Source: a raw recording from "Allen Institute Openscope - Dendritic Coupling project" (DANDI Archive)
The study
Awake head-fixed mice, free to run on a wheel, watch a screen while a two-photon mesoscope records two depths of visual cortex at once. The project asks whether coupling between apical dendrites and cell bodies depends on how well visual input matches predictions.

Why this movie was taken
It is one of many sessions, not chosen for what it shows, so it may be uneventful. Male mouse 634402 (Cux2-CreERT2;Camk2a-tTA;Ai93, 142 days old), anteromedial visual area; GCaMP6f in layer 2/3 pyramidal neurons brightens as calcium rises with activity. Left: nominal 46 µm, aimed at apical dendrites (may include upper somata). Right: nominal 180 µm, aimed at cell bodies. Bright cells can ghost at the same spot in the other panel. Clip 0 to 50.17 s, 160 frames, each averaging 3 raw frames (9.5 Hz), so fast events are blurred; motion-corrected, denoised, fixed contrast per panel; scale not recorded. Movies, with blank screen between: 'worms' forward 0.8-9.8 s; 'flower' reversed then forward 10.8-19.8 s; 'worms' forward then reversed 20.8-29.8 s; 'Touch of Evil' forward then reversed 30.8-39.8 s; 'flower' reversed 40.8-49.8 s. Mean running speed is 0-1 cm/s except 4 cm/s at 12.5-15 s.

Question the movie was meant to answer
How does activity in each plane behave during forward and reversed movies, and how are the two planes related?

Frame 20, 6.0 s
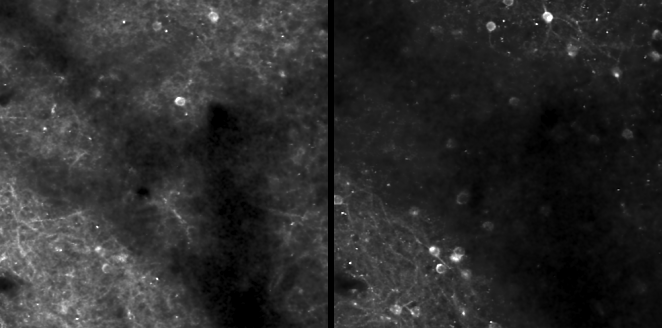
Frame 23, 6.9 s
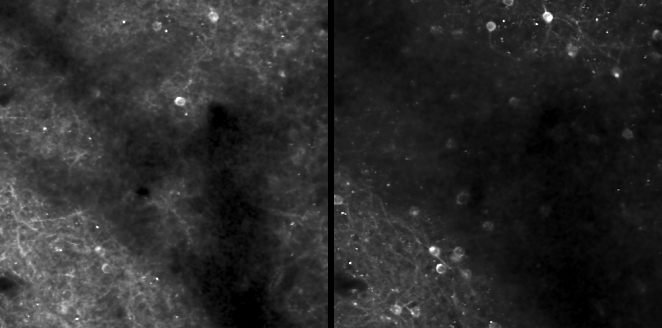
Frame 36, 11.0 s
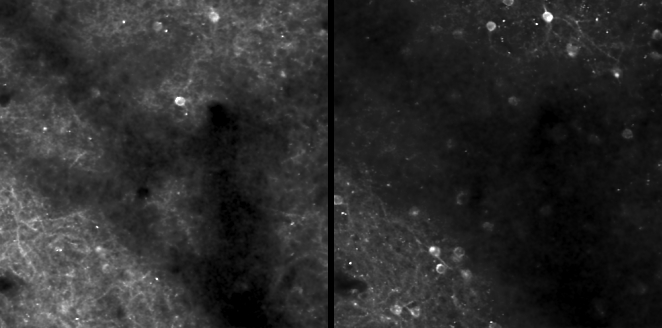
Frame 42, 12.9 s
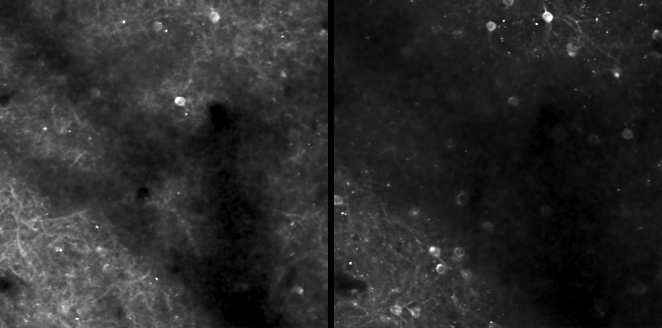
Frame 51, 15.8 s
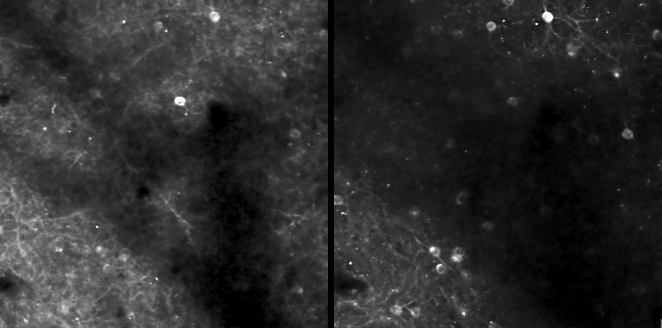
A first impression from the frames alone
One deep neuron fires about 5 s into every movie, whatever its content or direction. Seen: this soma is inconspicuous at rest and flares near 6.0, 15.8, 25.9, 36.0 and 46.1 s. Movies start at 0.8, 10.8, 20.8, 30.8 and 40.8 s, so every flare falls about 5.0-5.3 s after onset, in five of five presentations. These span three movies and include two that do not reverse (forward 'worms', reversed 'flower'), so neither one image nor a reversal is required. Inference: the cell may encode elapsed time since onset, respond to a visual transient built into all movies near the midpoint (for example a splice or skipped frame even in unreversed versions), or follow an internal rhythm near ten seconds. The movies have the same spacing, so this clip cannot separate these. Chance is less likely because the cell is otherwise quiet apart from one extra burst at 47.3 s.

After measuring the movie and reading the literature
A few cells fire mid-movie in one mouse
In one mouse, one cell in visual area AM brightened about 5.1 seconds after the start of five of five movies and one in primary visual cortex did so in four of five, across different films and directions; the cause is untested, though a shared event in the display fits best.

What is seen. One deep AM soma, almost silent otherwise, brightens by about 70-110% in five of five movies, 5.1 s after each starts, with one extra burst at 47.3 s. Fitted onsets agree within 46 ms, which an injection test shows is the floor of the method; the true jitter is probably at or below 0.1 s. A small spot below it and a superficial process join in. Their size relative to the soma varies from 0.10 to 0.97 and from 0.11 to 0.66, which suggests partly separate sources, but they could be processes of the same cell. The first reader's "one neuron" therefore stands as a minimum in AM. Some other superficial spots are probably crosstalk.

In the same mouse's V1, a blind search of 400 regions returned one site, and it fires at 5.0-5.2 s in four of five movies. Over both areas that is nine of ten presentations and eight film-and-direction variants, five of them unreversed midway; no single cell saw more than five. Keeping cells synchronous while shifting each cycle never reproduced the AM result in 60 shuffles with a 0.5 s window.

What speaks against a general rule. None of two other mice shows the 5.1 s lock. One of them has a cell that peaks at 2.7-3.3 s in all five movies, four above threshold. So latency shared across films is not limited to the middle. V1 also missed one variant that AM answered, and onset is about 0.6 s later than the arithmetic midpoint.

What is untested. The cause. Stimulus frames, photodiode, eye position and the other repeats were not available, and the record gives no reversal time. I favour an external event common to these movies, about 55%: jitter is small and two areas share the latency. Content coincidence (12%), elapsed-time coding (10%), learned expectation of a reversal (9%) and unmeasured behaviour (7%) remain. The cell in the second mouse lowered my first estimate for an external event and raised elapsed time.

Processing. Three-frame averaging and denoising blur events but should not place them at one phase; no lateral movement occurs at the lock. The excerpt matters more: five presentations of a whole session.

Literature. Precisely timed sparse responses to one repeated film are known in V1 (PMC8397750), V1 and AM-PM (PMC10619982). What is left is the shared latency across films in one mouse. No paper on this dandiset was found. Practical point: before reading mid-movie responses as prediction errors, compare unreversed movies, where the AM cell fired in two of two and the V1 cell in four of four.

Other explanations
Content coincidence (features of different films at similar times), about 12%: for, the 2.9 s cell in another mouse spans only two films; against, 9 of 10 presentations at one latency here.
Elapsed-time coding, about 10%: for, content independence, and a second mouse's cell at a different latency with wider spread (about 0.2 s), as a set of time-tuned cells would give; against, tight jitter at 5.1 s and the same latency in AM and V1. How tight a neural clock can be was not tested.
Learned expectation of a possible reversal, about 9%: explains firing in unreversed movies; needs naive-session data.
Eye movement, startle or other behaviour locked to the cycle, about 7%: wheel speed is near zero in most events; eyes unmeasured.
Imaging artefact, about 3%: no lateral shift at the lock; signals are cell- and dendrite-shaped. Axial motion was not measured. Crosstalk explains some left-panel ghosts, not the timing.
Free rhythm near 10 s, about 1%: AM and V1 clips would have to hold phase over about 16 cycles, if one session (inferred from equal age and 37414 raw frames).
Chance, about 1%. About 2% is left for causes not listed.
Could processing have made it? Averaging 3 frames blurs time to 0.32 s and limits jitter estimates; denoising may alter amplitude and spread signal locally; neither should create events at one phase of five movies. The 50 s excerpt could: it holds only five presentations, so the lock may not hold over the session.

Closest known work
Nearest: PMC8397750 (opened, passages). Mouse V1 L2/3 cells fire in brief episodes precisely timed to a repeated 30 s natural movie without cuts. Same: sparse, precise, repeatable events. Differs: one film, so timing can follow content. Left as new: a latency shared across films and directions, in one mouse, cause unknown.
PMC10619982 (opened, passages): V1 and AM-PM cells have movie-fields and the code is stronger where frames change most. Differs: one film, continuous or scrambled.
PMC13496207 (opened, passages): passive mice, medial visual and parietal cortex, stimulus-evoked ramps that encode elapsed time over 0.5-2.5 s. Differs: broad ramps, not a sharp event at 5 s.
PMC10849505 (search abstract only, not opened): timing and omission responses in V1 L2/3.
PMC10860604 (opened by keyword; no match for natural movie, flower or worms): earlier OpenScope project with other stimuli.

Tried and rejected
Raw event counts by phase: presentation 2 alone contributes 42 ROIs, soon after the running bout at 12.5-15 s, so they were not used as evidence of reliability. In that call other mice also show coincidences in 3 of 5 movies: at least 12 ROIs near 2.9 s in rec_15984982, and 11 near 1 s in the Gabor clip rec_15985535, so a 3-of-5 criterion is not evidence. Pixel map: rec_15984982 gave 7 blobs at 2.5-3.5 s, more than the 4 in the main movie at 4.5-6 s, and rec_15985535 up to 2 blobs with an imposed 10 s period; it does not prove locking. The rec_15984236 edge soma looked like a match there, but onsets run from about 4.6 s to the 5.6 s fit limit and it failed the ROI test. Chance locking in at least 4 of 5 is not zero: with 1.0 s windows, 0-8% of shuffles in the other clips give one or more ROIs. The fit searched only 4.2-5.6 s. The last line of a check was a hard-coded label, not a measurement, and is not used. rec_15984020 had only the pixel map, not the ROI test.

